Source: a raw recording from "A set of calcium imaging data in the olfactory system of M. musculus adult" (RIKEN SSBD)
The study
Two-photon GCaMP imaging in living adult mice of sensory neuron cell bodies, their axon terminals in glomeruli, and mitral/tufted cells. The collection was made to compare activity during nasal airflow with activity during odors at several dilutions.

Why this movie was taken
It is one trial of many, labelled benzaldehyde 1:2000 (odor and dilution inferred from the file label 'bz2000'). The target is olfactory bulb glomeruli, with signal thought to come from mitral/tufted cell dendrites (inferred). GCaMP variant is not recorded. Artificial sniffing, one cycle per 0.6 s, is inferred. Stimulus times are not recorded; an onset near 43 s is inferred from signal timing in sampled trials of the series, and odor offset is unknown. Both panels show the same 445 x 24 µm strip, 0.66 µm per pixel, enlarged 3x. Top: fluorescence in gray, lightly smoothed. Bottom: dF/F against the mean of 36-41 s, 4 µm blur: black no change, red +30%, yellow +80%, white +150% or more, blue -25%, cyan -50%. 262 frames, 0.107 s apart, each the mean of 3 scans, cover 36.0-63.9 s of a 70 s recording. There is no motion or bleaching correction, and detector offset is not subtracted.

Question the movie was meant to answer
Does fluorescence in this strip change during the benzaldehyde trial, and if so where, when and in what direction?

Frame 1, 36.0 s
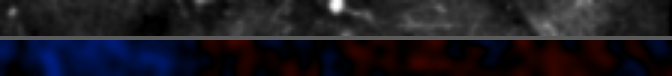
Glomeruli in the mouse olfactory bulb gather the axons of sensory neurons that express one odorant receptor. These axons release glutamate onto the apical tufts of mitral and tufted cells, whose dendrites probably supply most of the GCaMP signal here. Calcium enters the tufts with synaptic input and back-propagating spikes, while juxtaglomerular interneurons limit both transmitter release and tuft excitation. In other work, airflow alone can drive some glomeruli, partly because olfactory sensory neurons respond to mechanical stimuli, so tuft calcium can follow sniffing without odor. The trial asks whether dilute benzaldehyde adds to that activity, leaves it unchanged or suppresses it.

The tissue is now in its pre-odor state, about 7 s before the inferred onset. Diffuse neuropil patches separated by darker gaps fit dendritic tufts of several glomeruli, and the small, very bright body among them is possibly a juxtaglomerular soma or a thick dendrite in cross-section. Baseline is not uniform: across roughly 120 µm at the end far from the brightest neuropil, calcium sits modestly below its own 36-41 s average, while other territories lie near or slightly above theirs. That region may be in the trough of an airflow-locked rhythm, but one frame cannot separate this from slow drift or tissue movement.

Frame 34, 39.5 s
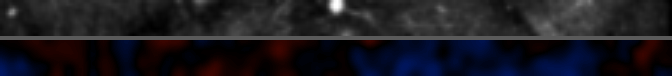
Before odor, the glomerular tufts already follow the artificial sniff. Far-end tufts swing about 5-8% to either side of baseline every 0.6 s, with crests near 36.4, 37.0, 37.5, 38.8 and 39.3 s, and the dimmer tufts between the bright body and the brightest neuropil mostly rise and fall with them. The low far-end calcium at 36.0 s was therefore one trough of this rhythm. Airflow is the likely driver: respiration-locked activity in the olfactory system is thought to arise mainly from the mechanosensitivity of sensory neurons to air pressure (PMC8007577).

The brightest neuropil runs about half a cycle out of step, cresting near 36.6, 37.3, 37.8 and 38.4 s when the far end is low, with a largest rise of about 10-12% at 37.3 s. Separate receptor inputs arriving at another sniff phase, or sniff-locked inhibition, could produce this, and so could small sniff-linked axial movement; lateral movement is negligible. The dim territory just beyond it shows no clear rhythm. Cycle height varies, so any odor effect must exceed swings of roughly 10%.

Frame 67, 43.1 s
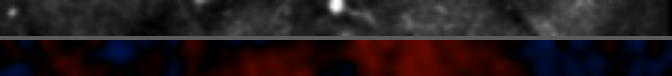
Tuft activity stays locked to the 0.6 s sniff, with crest height varying from cycle to cycle, and no territory clearly leaves its pre-odor range as the inferred onset arrives. The dimmer tufts between the bright body and the brightest neuropil reach about 10% above baseline at 40.0-40.1 s and are about 6% below it by 40.7 s. So brief a rise is one strong cycle of sniff-linked input rather than slow drift. The thin process beside the bright body rises with them.

At 42.4 s the far-end tufts and those on the other side of the bright body crest together at about 7-8%, with the thin process near 10%. By 43.0-43.1 s the far end has a weak crest, while the dimmer tufts reach about 10%. The brightest neuropil keeps swinging the opposite way, from about 6% below baseline at 42.3 s to slightly above it at 42.6 s, as it did earlier without odor. Unequal cycles suggest that each glomerulus receives its own amount of airflow-driven input.

The 43.1 s rise could be the first odor response, but it matches the 40.0 s crest. Only persistence over further sniffs would support an odor effect.

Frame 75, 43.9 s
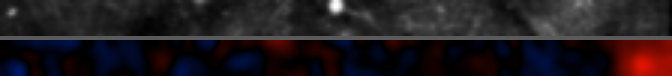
A dim glomerular territory just beyond the brightest neuropil, quiet until now, has switched on abruptly. Its calcium is at most slightly raised at 43.8 s, then jumps by roughly 15-25% by 43.9 s across about 30 µm, as far as the strip edge. The neighbouring brightest tufts stay flat or slightly low and the very bright body holds position, so a field-wide change or sideways shift is unlikely. So fast a rise, confined to one territory, fits synchronous sensory input that depolarises the tufts of mitral/tufted cells sharing a glomerulus. This territory did not follow the pre-odor sniff rhythm, which makes it the strongest candidate so far for an odor response, but it has only just begun and its persistence is untested.

The dimmer tufts that were raised at 43.1 s did not stay up: they return near baseline at 43.3 s, rise again to about 10% at 43.5-43.6 s, then fall back. Two crests about 0.6 s apart continue the pre-odor sniff rhythm and do not support a sustained odor response there.

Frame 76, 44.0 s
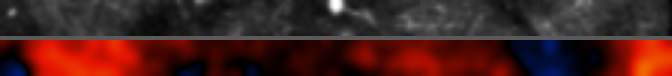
Calcium now surges in a second glomerular territory. In a single 0.1 s step, the far-end tufts go from slightly below baseline to roughly 25-35% above it across about 70 µm, far more than in their earlier cycles. The territory that switched on at 43.9 s climbs further, to about 30-50%, so its rise was not a one-frame flicker.

Two separated territories rising within about 0.1 s suggest that one inhalation drove both sensory inputs. Benzaldehyde is the likely cause in the territory that was silent before. The far-end tufts already followed the sniff, so a change in airflow could add to their rise. The lag could reflect receptor sensitivity or tuft excitability, but it is only one frame. The dimmer tufts between them rise just 10-20%, at most slightly beyond their pre-odor range.

The brightest neuropil and the adjoining gap stay slightly low, arguing against a field-wide change. Interneuron inhibition could contribute, but this dip resembles the ones it made in each earlier sniff.

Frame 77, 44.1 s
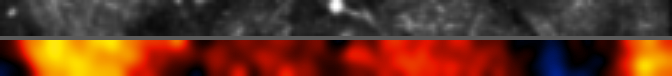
Both strongly responding glomerular territories are still taking up calcium. In 0.1 s, the far-end tufts climb from roughly 25-35% to 60-80% above baseline, and the territory beyond the brightest neuropil reaches about 70% at its core. Sensory axons are probably still releasing glutamate, with tuft spiking adding calcium, although GCaMP's own lag prolongs the rise.

The dimmer tufts between the bright body and the brightest neuropil now reach about 25-35%, more than twice their pre-odor crests. Tufts on the other side of the body rise to about 10-25%. This weaker activity could reflect less sensitive receptor inputs, or out-of-focus light from active dendrites.

The gap stays near baseline and the brightest neuropil slightly low at its near edge, so the response is graded between territories rather than field-wide. Its size and its spread to a previously silent territory favour benzaldehyde, but it has lasted less than one inferred sniff.

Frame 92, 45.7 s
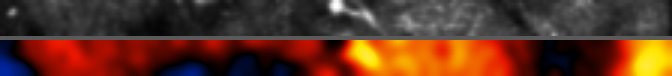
The odor response outlasts the first inferred sniff and is renewed with every following one, which favours sustained sensory drive over a spontaneous bout. Far-end tufts crest at 44.2, 44.7 and 45.3 s, and the territory beyond the brightest neuropil at 44.1, 44.7 and 45.2 s, matching the 0.6 s inhalation cycle.

The territories follow different courses. Far-end crests go from about 70% to 85% above baseline and then fall to 55%, with a trough near 20% at 45.7 s, possibly through sensory adaptation. The dimmer tufts beside the bright body instead build over three sniffs, from about 35% to 80% and 90%, before a trough near 50%. Fine dendrites there brighten with the thin process, making out-of-focus light an unlikely main cause; slower-recruiting input is more plausible. Adapting and facilitating patterns over successive sniffs are already present in the glutamate input to mitral/tufted cells (PMC8059884). The bright body itself changes little.

The territory beyond the brightest neuropil crests at about 105-110% and falls only to 60-70% between sniffs. The brightest neuropil stays flat or slightly low, and tufts on the body's other side drift back towards baseline, so recruitment remains selective. In the companion trial, raising airflow without odor drives far-end tufts to about 45-50% but leaves the territory beyond the brightest neuropil flat, so odor specificity is clearer in that territory than at the far end.

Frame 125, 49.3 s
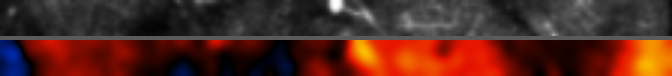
Odor-driven excitation keeps returning with every 0.6 s sniff, and it wanes in some glomeruli more than others. Far-end tufts crest near 46.0, 46.6, 47.1, 47.8, 48.4 and 48.9 s at about 37-44% above baseline, with troughs near 11-21%, so their drive has almost stabilised after the large first sniffs. The dimmer tufts beside the bright body lose more: their crests fall from about 85% at 46.6 s to 60% at 48.4 s and 50% at 49.1 s, and the thin process weakens with them. The territory beyond the brightest neuropil holds crests of about 80-90%, reaching each one roughly 0.1 s before the far end. Receptor adaptation, reduced glutamate release or interneuron inhibition could lower the dimmer tufts' response, while odor removal would not explain such stable neighbours.

A small spot between the far end and the bright body rises from about 30% at 45.7 s to about 50% by 47.4-48.4 s, then fades to about 25%, possibly a slowly recruited dendrite or soma. The extreme far edge sinks to about 10-15% below baseline, which fits inhibition, though a slight shift of the small bright structure there or bleaching could mimic it. The brightest neuropil stays within about 10% of baseline, opposite in phase to the far end as before odor.

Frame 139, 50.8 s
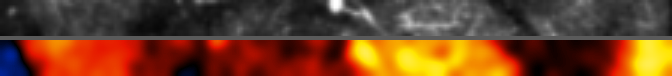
The tufts continue to be re-excited at the sniff rate, and the response now strengthens in two territories. Far-end tufts swing between about 13-20% and 32-37% above baseline, with highs at 49.6, 50.2 and 50.8 s, close to the inferred 0.6 s cycle. The dimmer tufts beside the bright body follow, and their crests grow from about 45% to 50% and then 65%, with the thin process joining in.

The territory beyond the brightest neuropil is already near 95% at 50.0 s, while the dimmer tufts are still low, and it is high again at 50.6-50.7 s, before they recover. Its crests climb to about 100%, so drive there is rising rather than adapting. This lead resembles the order at odor onset, so its receptor input may be more sensitive or faster.

The brightest neuropil swings about 1-9%, highest when the far end is low, as it did before odor. Lateral tissue movement is negligible, and the responding territories swing two or more times further than before odor, so movement is an unlikely main cause of their rhythm. The extreme far edge remains about 10% low throughout, so inhibition and slow drift are still unresolved there.

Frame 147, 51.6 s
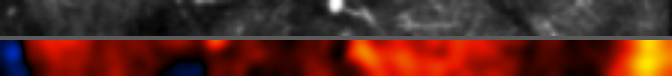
The next sniff-rate cycle re-excites the glomeruli unequally, so the growing peaks of the dimmer tufts beside the bright body did not continue. Between 50.9 and 51.1 s the far-end tufts fall from about 30-40% to 15-20% above baseline, and the dimmer tufts from about 60% to 35%. The far end then recovers fully by 51.3 s, about 0.5 s after its last peak, and falls again by 51.6 s. The dimmer tufts reach only about 50% at 51.4 s and sink to about 30%. Weaker receptor drive or stronger juxtaglomerular inhibition in that glomerulus could explain the smaller peak.

The territory beyond the brightest neuropil reaches its own trough, about 65%, at 51.0 s, is already rising at 51.1 s, and peaks near 110% at 51.2-51.3 s while the far end is still climbing. It therefore swings as fully as the others but earlier, which again suggests faster or more sensitive input. The brightest neuropil stays within about 10% of baseline, so a field-wide artifact is unlikely, although local axial movement could sharpen the abrupt fall.

The small spot between far end and bright body is active again and stays high through the 51.1 s trough, possibly reflecting a separate cell.

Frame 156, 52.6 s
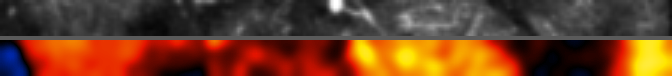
Odor-driven excitation of the glomeruli continues at the sniff rate, and the dimmer tufts beside the bright body recover from their smaller peak. Far-end tufts rise to about 35% above baseline by 51.9 s, fall to about 12% by 52.2-52.3 s, and return to 35-40% by 52.5-52.6 s. Troughs near 51.1, 51.6 and 52.2 s fit renewed receptor input each inferred 0.6 s sniff. The dimmer tufts follow with peaks of about 45% and then 60%, so their weak cycle was probably variable drive or inhibition rather than lasting adaptation.

The territory beyond the brightest neuropil leads again, reaching about 110% at 51.8 s before the dimmer tufts climb.

The brightest neuropil is slightly higher at the 51.6 and 52.2 s troughs and lower at the peaks, as it was before odor, so this opposition does not need odor-driven neighbours. Input arriving at another sniff phase, sniff-locked inhibition or small axial movement could cause it. The small spot stays high through the trough, supporting a separate source.

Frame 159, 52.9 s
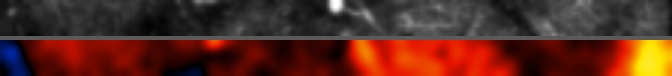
The glomeruli are relaxing between sniffs, with the next bout of input already arriving in one of them. Far-end tufts fall from about 38% to 15-20% above baseline by 52.9 s, and the dimmer tufts beside the bright body from about 60% to 30%. This low phase comes about 0.6 s after the last, as expected if receptor drive pauses each sniff. Calcium stays above baseline, probably because clearance and GCaMP decay are incomplete before the next input.

The territory beyond the brightest neuropil dips to about 65-70% at 52.7-52.8 s, then recovers to roughly 80-90% by 52.9 s while the others are still falling. Its lead therefore repeats, favouring faster or more sensitive input over one shared movement artifact.

The brightest neuropil rises from near baseline to about 10-13% at 52.8 s, again opposite to its neighbours. The same opposition was present before odor, so it is more likely a fixed feature of each sniff than release from odor-driven inhibition; local axial movement remains possible. The small spot stays active throughout.

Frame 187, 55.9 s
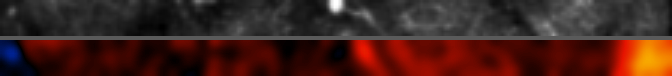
The odor-driven tufts go through five more full sniff cycles with little loss of strength, then the fall at 55.9 s goes deeper than any trough of this stretch. Far-end tufts crest near 53.1, 53.8, 54.3, 54.9 and 55.5 s at about 30-40% above baseline, relax to about 13-18% between, and drop to 5-10% by 55.9 s. The dimmer tufts beside the bright body crest at about 40% each time before falling to about 15%, and the thin process fades from about 70% at 53.9 s to 20%.

The territory beyond the brightest neuropil keeps cresting at 100-110%, each time slightly ahead of the far end, its strongest sustained activity of the trial. Such steady crests late in the response argue against progressive receptor adaptation there. It then sinks to about 60% by 55.9 s, and the small spot fades too.

This shared fall probably reflects reduced receptor drive, perhaps odor offset or a weak sniff; a deep trough remains possible until recovery fails. The brightest neuropil has crept up to about 10% while still swinging opposite to the far end, which argues against a field-wide loss of signal.

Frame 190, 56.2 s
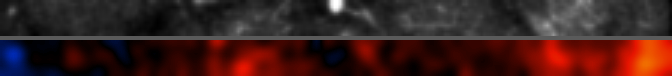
The odor-driven tufts are losing excitation without the recovery a sniff would bring, while the so far nearly unresponsive brightest neuropil starts to rise. Far-end tufts slip from about 7% above baseline to baseline by 56.1 s and stay there, although a crest was due then. The dimmer tufts beside the bright body fall to about 5%, and the thin process weakens further. The territory beyond the brightest neuropil also declines, from about 60% to 45%. The far end has now missed its expected crest after its last one at 55.5 s, which favours reduced receptor drive, possibly odor offset, over an ordinary trough.

The brightest neuropil climbs steadily over 0.3 s, to about 20% overall and 30% at its near edge, beyond its sniff-linked swings so far. Tufts on the bright body's other side reach about 13%, no more than in earlier sniffs. The brightest neuropil could be released from inhibition as its neighbours fall quiet, or receive a delayed excitatory input of its own. Its fine structure brightens in place, so sideways movement is not the cause, but axial movement is not excluded.

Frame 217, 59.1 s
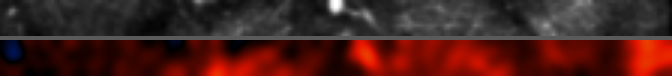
The brightest neuropil now takes its turn: for about 3 s after the odor-driven tufts fall quiet, it carries the strongest activity in the strip. It reaches about 30% above baseline at 56.4 s and peaks near 40% at 57.6-57.7 s, with 50-60% at its near edge, then declines to 10-15% by 59.1 s. It still swings every 0.6 s, and its dendritic texture brightens in place, so sniff-driven excitation of this glomerulus is probable. Release from inhibition when neighbouring drive ended could start it, as could a slow input of its own. In the companion airflow trial it stays within about 10%, so this late rise belongs to the odor trial.

The far-end and dimmer tufts have stayed out of the odor response for about five inferred sniffs, so their strong receptor drive has probably ended, most simply by odor offset. Far-end tufts reach only about 13% above baseline. The dimmer tufts hover around baseline, dipping about 5% below it at 58.3 s, then regain about 18% and the thin process about 25-35% by 59.1 s, near a strong pre-odor cycle.

The territory beyond the brightest neuropil falls to about 25% by 56.8 s, then climbs again to about 50% at 58.8 s, now cresting together with the brightest neuropil rather than ahead of the far end. A small spot between the far end and bright body surges to about 60-70% at 57.1-57.6 s, then fades, suggesting a separate late-active cell. The extreme far edge, low since about 45 s, returns to near baseline by 57.2 s.

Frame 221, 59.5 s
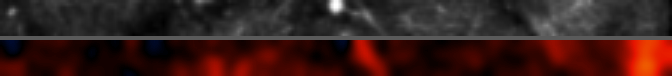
The dimmer tufts beside the bright body relax from their 59.1-59.2 s crest, within one inferred sniff. Their calcium falls from about 18% above baseline to roughly 5% by 59.5 s, and the thin process drops from about 35% to 15-20%. The 0.6 s rhythm has run through the whole movie, so this is best read as the trough of a sniff cycle rather than an end of input or renewed odor drive. Tufts on the body's other side also subside, and far-end tufts stay close to baseline.

The territory beyond the brightest neuropil instead climbs from about 35% to 45% at 59.4 s as the others relax. During the odor response it led them by only about 0.1 s; now it is roughly half a cycle out of step. It probably follows another sniff-linked input, with residual odor or airflow as possible drivers.

The brightest neuropil dips at 59.2 s and rises to about 14%, or 20% at its near edge, by 59.4 s. Its opposition to the dimmer tufts has been present since before odor, so it does not by itself show inhibition; small axial movement is not excluded.

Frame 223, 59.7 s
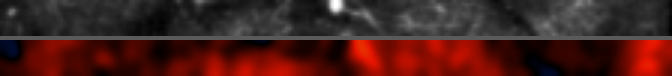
The dimmer tufts beside the bright body are excited again, about one inferred sniff after their 59.1 s crest. Calcium rises there from about 5% to 18% above baseline within 0.2 s, and the thin process recovers from about 15% to 25-30%. The rise is only slightly beyond the pre-odor range, so airflow could drive it as readily as residual odor.

Tufts on the body's other side rise to about 13%, and the far end from 3% to 11%, so the strong odor response has not returned. The territory beyond the brightest neuropil crested at 59.4 s and now declines from about 40% to 30%, remaining roughly half a cycle out of step with the dimmer tufts.

The near edge of the brightest neuropil drops from about 13% to 4% as the dimmer tufts rise. This is the same opposition seen in every phase of the trial; sniff-locked input at another phase, inhibition or small axial movement could each explain it.

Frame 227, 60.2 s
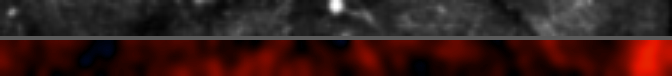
The dimmer tufts beside the bright body complete another sniff-length cycle of excitation and relaxation, supporting the view that a weak rhythmic input persists after the strong odor response. Their calcium peaks at about 23% above baseline at 59.8 s, 0.6-0.7 s after the previous crest, then falls to about 5% by 60.2 s. The thin process, the tufts on the body's other side and the far end peak and decline with them, so these dendrites probably share sniff timing. Airflow could supply this drive, and residual odor cannot be excluded.

The territory beyond the brightest neuropil holds near 30% while the others fall, so its input or calcium clearance follows a different course. The brightest neuropil recovers to about 10% at 60.1 s, a weak repeat of the opposite change.

The extreme far edge, near baseline since about 57 s, now rises slightly above it. Its recovery soon after the odor-driven tufts fell quiet argues against bleaching as the cause of its earlier deficit and is compatible with inhibition during odor, although slight tissue movement could still mimic it.

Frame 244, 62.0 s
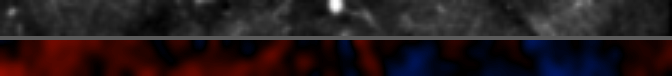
The last strongly driven glomerulus now returns to rest. Calcium in the territory beyond the brightest neuropil falls from about 30% above baseline to 15-20% by 60.5 s, rebounds slightly at 61.3 s, and is within about 10% of baseline from 61.7 s. Its longer tail could reflect a more sensitive receptor still driven by residual odor, or slower loss of sensory input; GCaMP decay alone is unlikely to last this long. Prolonged input after odor offset has been seen in the glutamate signal of some glomeruli (PMC8059884).

Weak sniff-paced activity persists elsewhere. The dimmer tufts beside the bright body dip at 60.6, 61.3 and 61.9-62.0 s, with crests of about 5-7% at 61.0 and 61.6 s, a spacing of about 0.6 s that matches the pre-odor rhythm. Tufts on the body's other side stay about 5-12% raised.

The brightest neuropil ends its late rise, settling about 2-4% below baseline after 61 s. It still lifts slightly at each dip of the dimmer tufts, near 60.7, 61.3 and 61.8 s, so its opposition continues at the small pre-odor scale. The extreme far edge fluctuates by about 5-8% around or above baseline.

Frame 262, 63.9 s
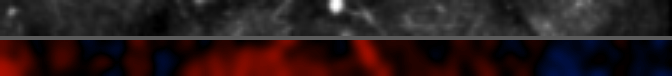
The glomeruli are back in a weakly active state like that before odor, with no return of the strong drive seen from about 44 to 56 s. Far-end tufts rise briefly to about 14% above baseline at 62.2-62.3 s, then subside to 0-8% by 63.9 s, far below their odor peak of about 85%. The territory beyond the brightest neuropil stays near baseline, so its odor-linked tail has ended.

Sniff-rate input probably continues. Tufts on the bright body's other side are raised near 62.2, 62.8, 63.3 and 63.9 s, with dips at 62.4, 63.1 and 63.6 s. The dimmer tufts are slightly low until 63.2 s, then crest at about 9% at 63.4 s with the thin process near 20%, and both rise weakly again at 63.9 s. Airflow could drive this, as before odor.

The extreme far edge alternates between about 0 and 13% at the same pace around a small bright structure, so tissue movement may explain part of its behaviour. The brightest neuropil averages about 2-3% below baseline, still opposite to the dimmer tufts, which fits slow drift or bleaching as well as inhibition.

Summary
In each glomerulus, sensory axons expressing one odorant receptor excite mitral/tufted dendrites, the probable source of this GCaMP signal, while local interneurons restrain them. From 36 to 43 s most tufts already followed the artificial sniff, swinging roughly 5-10% every 0.6 s, probably driven by airflow; the brightest neuropil swung the opposite way. At 43.9-44.1 s, the previously silent territory beyond the brightest neuropil and then the far-end tufts switched on within about 0.1 s of each other, reaching 60-80% above baseline and then about 85-110% by 44.7 s. The dimmer tufts beside the bright body built up over three sniffs, to about 90% at 45.4 s. Every sniff until 55.5 s renewed the response. Far-end crests settled at 30-40%, the dimmer tufts declined to about 40%, and the territory beyond the brightest neuropil dipped to crests of 85% and then recovered to 100-110%. The strong drive ended at about 55.9-56.2 s. The brightest neuropil then rose to about 40% at 57.7 s before fading by 61 s, and the territory beyond it returned to baseline near 62 s. Weak sniff-paced activity continued to the end.

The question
Yes: calcium rises in this strip during the trial, and the increase is selective. It begins at 43.9-44.1 s in the two outer territories, crests at 44.7 s at the far end and 45.4 s in the dimmer tufts, and lasts in most tufts until about 56 s. The 44.1 and 52.6 s frames show strong territories beside a nearly unresponsive brightest neuropil; 36.0 and 63.9 s show the weaker states before and after. Decreases are small (about 10-15% at the extreme far edge) and could reflect tissue movement. A companion trial of the same strip with increased airflow and no odor qualifies the cause: far-end tufts rose there to about 45-50%, starting near 44.2-44.4 s, and tufts on the bright body's other side and the dimmer tufts to about 25%, while the territory beyond the brightest neuropil stayed within about 6%. Benzaldehyde is therefore the likely cause in that territory and of most of the dimmer tufts' response, but airflow may contribute to the far-end response. Single trials without recorded stimulus times cannot prove either.

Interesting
1. The territory beyond the brightest neuropil, which did not respond to airflow, crests about 0.1 s before the far end and slightly more before the dimmer tufts through most of the response, and outlasts them. Its receptor may be more sensitive or its input faster. After 56 s it instead crests with the brightest neuropil, so its drive may change. Confidence is high for the lead, low for the cause. Faster imaging of axon terminals and tufts across dilutions, aligned to recorded airflow, would test this.

2. The brightest neuropil rises to about 40% (50-60% at its near edge) for some 3 s after the others fall quiet, which does not happen in the airflow trial. This could be release from inhibition or a delayed input. Its small sniff-by-sniff opposition to its neighbours is separate: it occurs before odor, during airflow and after 61 s, so it is not evidence for odor-driven lateral inhibition. In other work, suppression of mitral/tufted calcium usually came with reduced glutamate input, with little sign of lateral inhibition (PMC8059884). Confidence is high that the late rise occurs, low for its cause. Repeated trials with axial motion tracking, glutamate imaging and then local GABA receptor block would separate the options.

3. A small spot between the far end and bright body is recruited gradually, stays active through sniff troughs, and surges to about 60-70% at 57.1-57.6 s. It could be a separate juxtaglomerular cell or dendrite. Confidence is low to moderate. Cell-type labelling and volumetric imaging over repeated trials would identify it.

